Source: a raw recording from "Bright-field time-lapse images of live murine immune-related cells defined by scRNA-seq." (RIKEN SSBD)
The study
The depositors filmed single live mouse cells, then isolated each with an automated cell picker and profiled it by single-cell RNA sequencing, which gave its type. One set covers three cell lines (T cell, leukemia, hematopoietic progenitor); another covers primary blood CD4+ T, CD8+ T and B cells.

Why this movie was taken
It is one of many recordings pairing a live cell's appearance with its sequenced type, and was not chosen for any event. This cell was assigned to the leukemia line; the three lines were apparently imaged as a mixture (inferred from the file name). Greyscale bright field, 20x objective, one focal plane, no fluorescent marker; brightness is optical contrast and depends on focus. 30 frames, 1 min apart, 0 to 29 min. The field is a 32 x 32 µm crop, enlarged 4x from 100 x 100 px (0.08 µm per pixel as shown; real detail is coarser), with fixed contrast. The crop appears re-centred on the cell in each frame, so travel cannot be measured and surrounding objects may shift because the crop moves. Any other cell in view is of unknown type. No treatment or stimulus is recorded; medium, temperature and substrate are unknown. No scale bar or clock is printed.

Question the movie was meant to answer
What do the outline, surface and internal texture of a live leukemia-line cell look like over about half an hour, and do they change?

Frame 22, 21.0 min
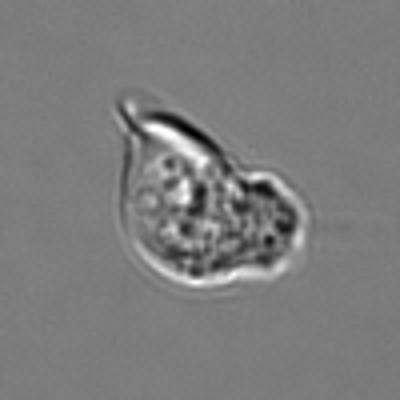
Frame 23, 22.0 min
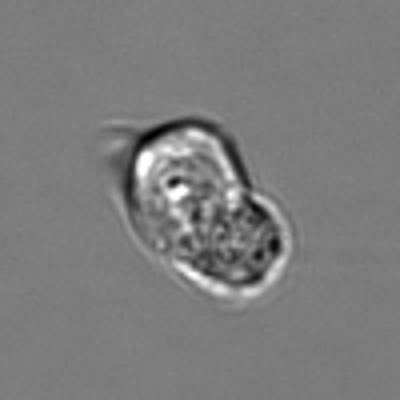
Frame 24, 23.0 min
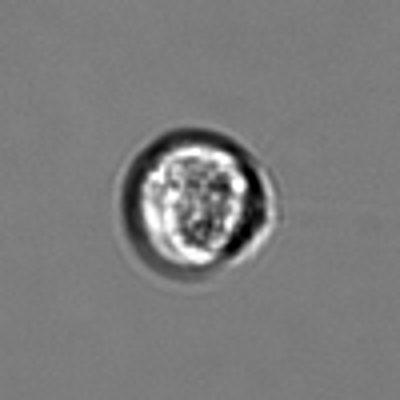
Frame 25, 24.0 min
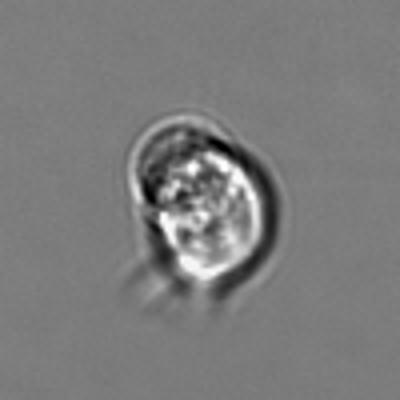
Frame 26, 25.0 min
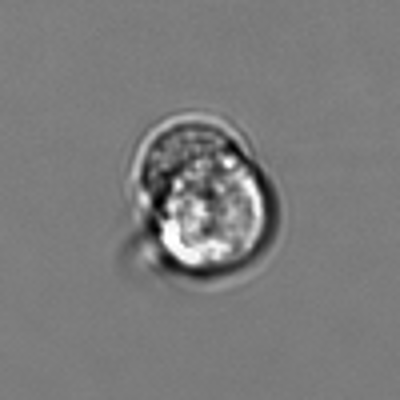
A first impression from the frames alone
The cell may reverse by standing up on its rear and toppling over, rather than by repolarising. Seen: rim contrast inverts in an ordered sequence. It inverts first on one front flank (21 min), then round the whole front lobe (22 min), then almost all of the outline (23 min). At 24-25 min the body keeps the inverted rim while a finely granular lobe beside it keeps ordinary contrast. By 26 min inversion remains mainly at the new leading end, and at 27 min it is gone. A uniform focus change would not treat the two ends differently. Inference: the front lifts, the cell pivots on a low rear attachment, and it lands front last. It would then travel the opposite way with the same granular lobe trailing. Established knowledge: in crawling leukocytes the uropod is often a stable rear and reversal often goes by turning. A vertical flip would be a different route to a U-turn. Rolling, fluid drift or a newly made rear remain possible.

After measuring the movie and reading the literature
Crawling cell may lift, swing and reverse
In one movie of one crawling mouse leukemia-line cell, the body appears to rise above the dish while the tail end stays low, end up on the other side of that tail within a few minutes, and head back the way it came, but one focal plane cannot prove the height and a push from the medium is not excluded.

This rests on one event in one cell, in 1 of 6 movies. The deciding tests (height by z-stack or contact imaging, a rear marker, a flow reference during the event, faster sampling) cannot be run on this record.

A crawling leukocyte keeps a leading front and a trailing rear. To go back it can steer round, rebuild its polarity, or be turned passively. The first reader proposed another route: standing on the rear and toppling over.

The optical observation holds. The inverted share of the outline is at most 0.24 through frame 22, reaches 0.76 at frame 24 and falls to 0.13 at frame 28. The start at 21 min is visible but not above the earlier range. A uniform focus change is ruled out by opposite contrast at two ends of the cell in one frame, with the body's dark edge crossing the lobe. Frame 24 is not an ordinary rounded cell: the resting cell has the same footprint but a nearly neutral rim. A simulation with assumed optics gives this polarity for an object above the focal plane of an inverted microscope. The body was therefore probably raised, by an unknown amount.

The faint fixed background makes travel readable: 319 of 323 accepted pairs agree. The cell moved about 52 um left, then about 31 um back. Between frames 22 and 27 the body passes from one side of the lobe to the other; in frames 22-25 the centroid moved about 15 um and the lobe about 7 um. This favours a retained rear, but the lobe fits are off by up to about 2 um and its fitted size varies, so its identity is inferred.

Several results go against the strict claim. The rear slid. Blurred protrusions at the lower left in frames 25-26 allow a sideways swivel. The speck, fixed in frames 1-9, is displaced by frame 28 and moves 3.5 um in the cell's direction by frame 30, as drift, a pull or a stage step would give. None of five other movies repeats the sequence; one leukemia cell inverts only its front and does not reverse; a progenitor cell shows dark rims throughout. No other reversal was available for comparison. Cause and mechanism are untested.

The record is silent and no paper was found. The nearest paper opened, PMC8058417, describes a front-detached, rear-attached lymphocyte state under flow; PMC5614560 shows free-standing leading sheets in HL-60 cells. What is left as new is one apparent raised-body reversal without recorded flow. A fast z-stack with a rear marker and fixed beads in still medium would decide it.

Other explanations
1. Uniform focus or stage shift in z. FOR: contrast depends on focus; no strong focus reference during the event. AGAINST: opposite contrast at two ends in the same frame. About 0.03 as the whole cause.

2. Rounding up and making a new rear. FOR: round footprint at frame 24, no rear marker, variable fitted lobe size, 1-min gap between frames 24 and 25. AGAINST: resting round cells of equal area have near-neutral rims; the ordinary-contrast lobe lies along a continuous path. About 0.25.

3. Passive push by medium drift on a tail-held cell. FOR: the speck, fixed in frames 1-9, is displaced by frame 28 and moves 3.5 um in +x between frames 28 and 30, the cell's direction; the cell is then round. A stage step would look the same. AGAINST: the fibre line stays within rows 40-47 in frames 17-24 (weak signal), which says little about x; protrusions persist in frames 25-26. About 0.25 as the driver; it would explain the swing without abolishing the lift.

4. Elastic recoil of the trailing fibre. FOR: the fibre lies behind the lobe and the lobe first slides that way. AGAINST: the body leaves the fibre line, passes the lobe and continues. About 0.1.

5. A second cell. AGAINST: similar footprint before and after, no cell seen entering. Below 0.03.

Rivals 3 and 4 are causes and overlap with the best explanation, so the figures do not sum to one.

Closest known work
NEAREST, opened by keyword: PMC8058417, human T lymphocytes under flow. Same: it describes two states, front attached with rear detached, and front detached with rear attached, the latter giving downstream orientation (crediting Hornung et al. 2020, not opened); it also describes lymphocytes swimming near a non-adhesive surface. Differs: flow imposed, primary human T cells, no lift-and-swing reversal in the passages read. LEFT AS NEW: one apparent instance, in a mouse leukemia-line cell with no flow recorded, of a raised body passing to the other side of its low rear with travel reversed.

PMC5614560, opened by keyword: HL-60 cells by lattice light sheet. Same: leading sheets can stand free of the surface, and pseudopods are linked with turning. Differs: no whole-body lift on the rear in the passages read.

PMC3428288, opened by keyword: T cells on ICAM-1 at about 6 um/min with a marked rear; no lifted reversal in the passages read.

PMC2276041, not opened (abstract): T cells with rapid directional oscillations in 3-D matrix.

PMC10431918, not opened (abstract opening): neutrophil rear detachment during extravasation.

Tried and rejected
Circle fits in frames 21, 24 and 28 failed or were unreliable and were dropped; those in frames 25-26 are off the lobe by about 2 um by eye. The angular inner/outer index was noisy on concave outlines and cannot separate inverted from neutral by its mean; the path-based index overcalls neutral round rims. The fibre as a focus standard was too weak. Rim contrast was not converted to height because grey scale, aperture and index are unknown. A simpler registration agreed with the all-pairs one.

Could processing have made it? The data are single-plane with no projection or averaging. Cropping, re-centring, bicubic enlargement and fixed contrast cannot invert one end of a cell and not the other; at most a few hundred of 160,000 pixels saturate. Re-centring could fake travel, which is why background registration was used; if that background is fixed to the camera, a lateral stage step would still read as motion. One-minute sampling could hide an in-plane swing or a new rear.

Not opened: plate2_31, plate15_2 (limit of five). Two final searches were refused.

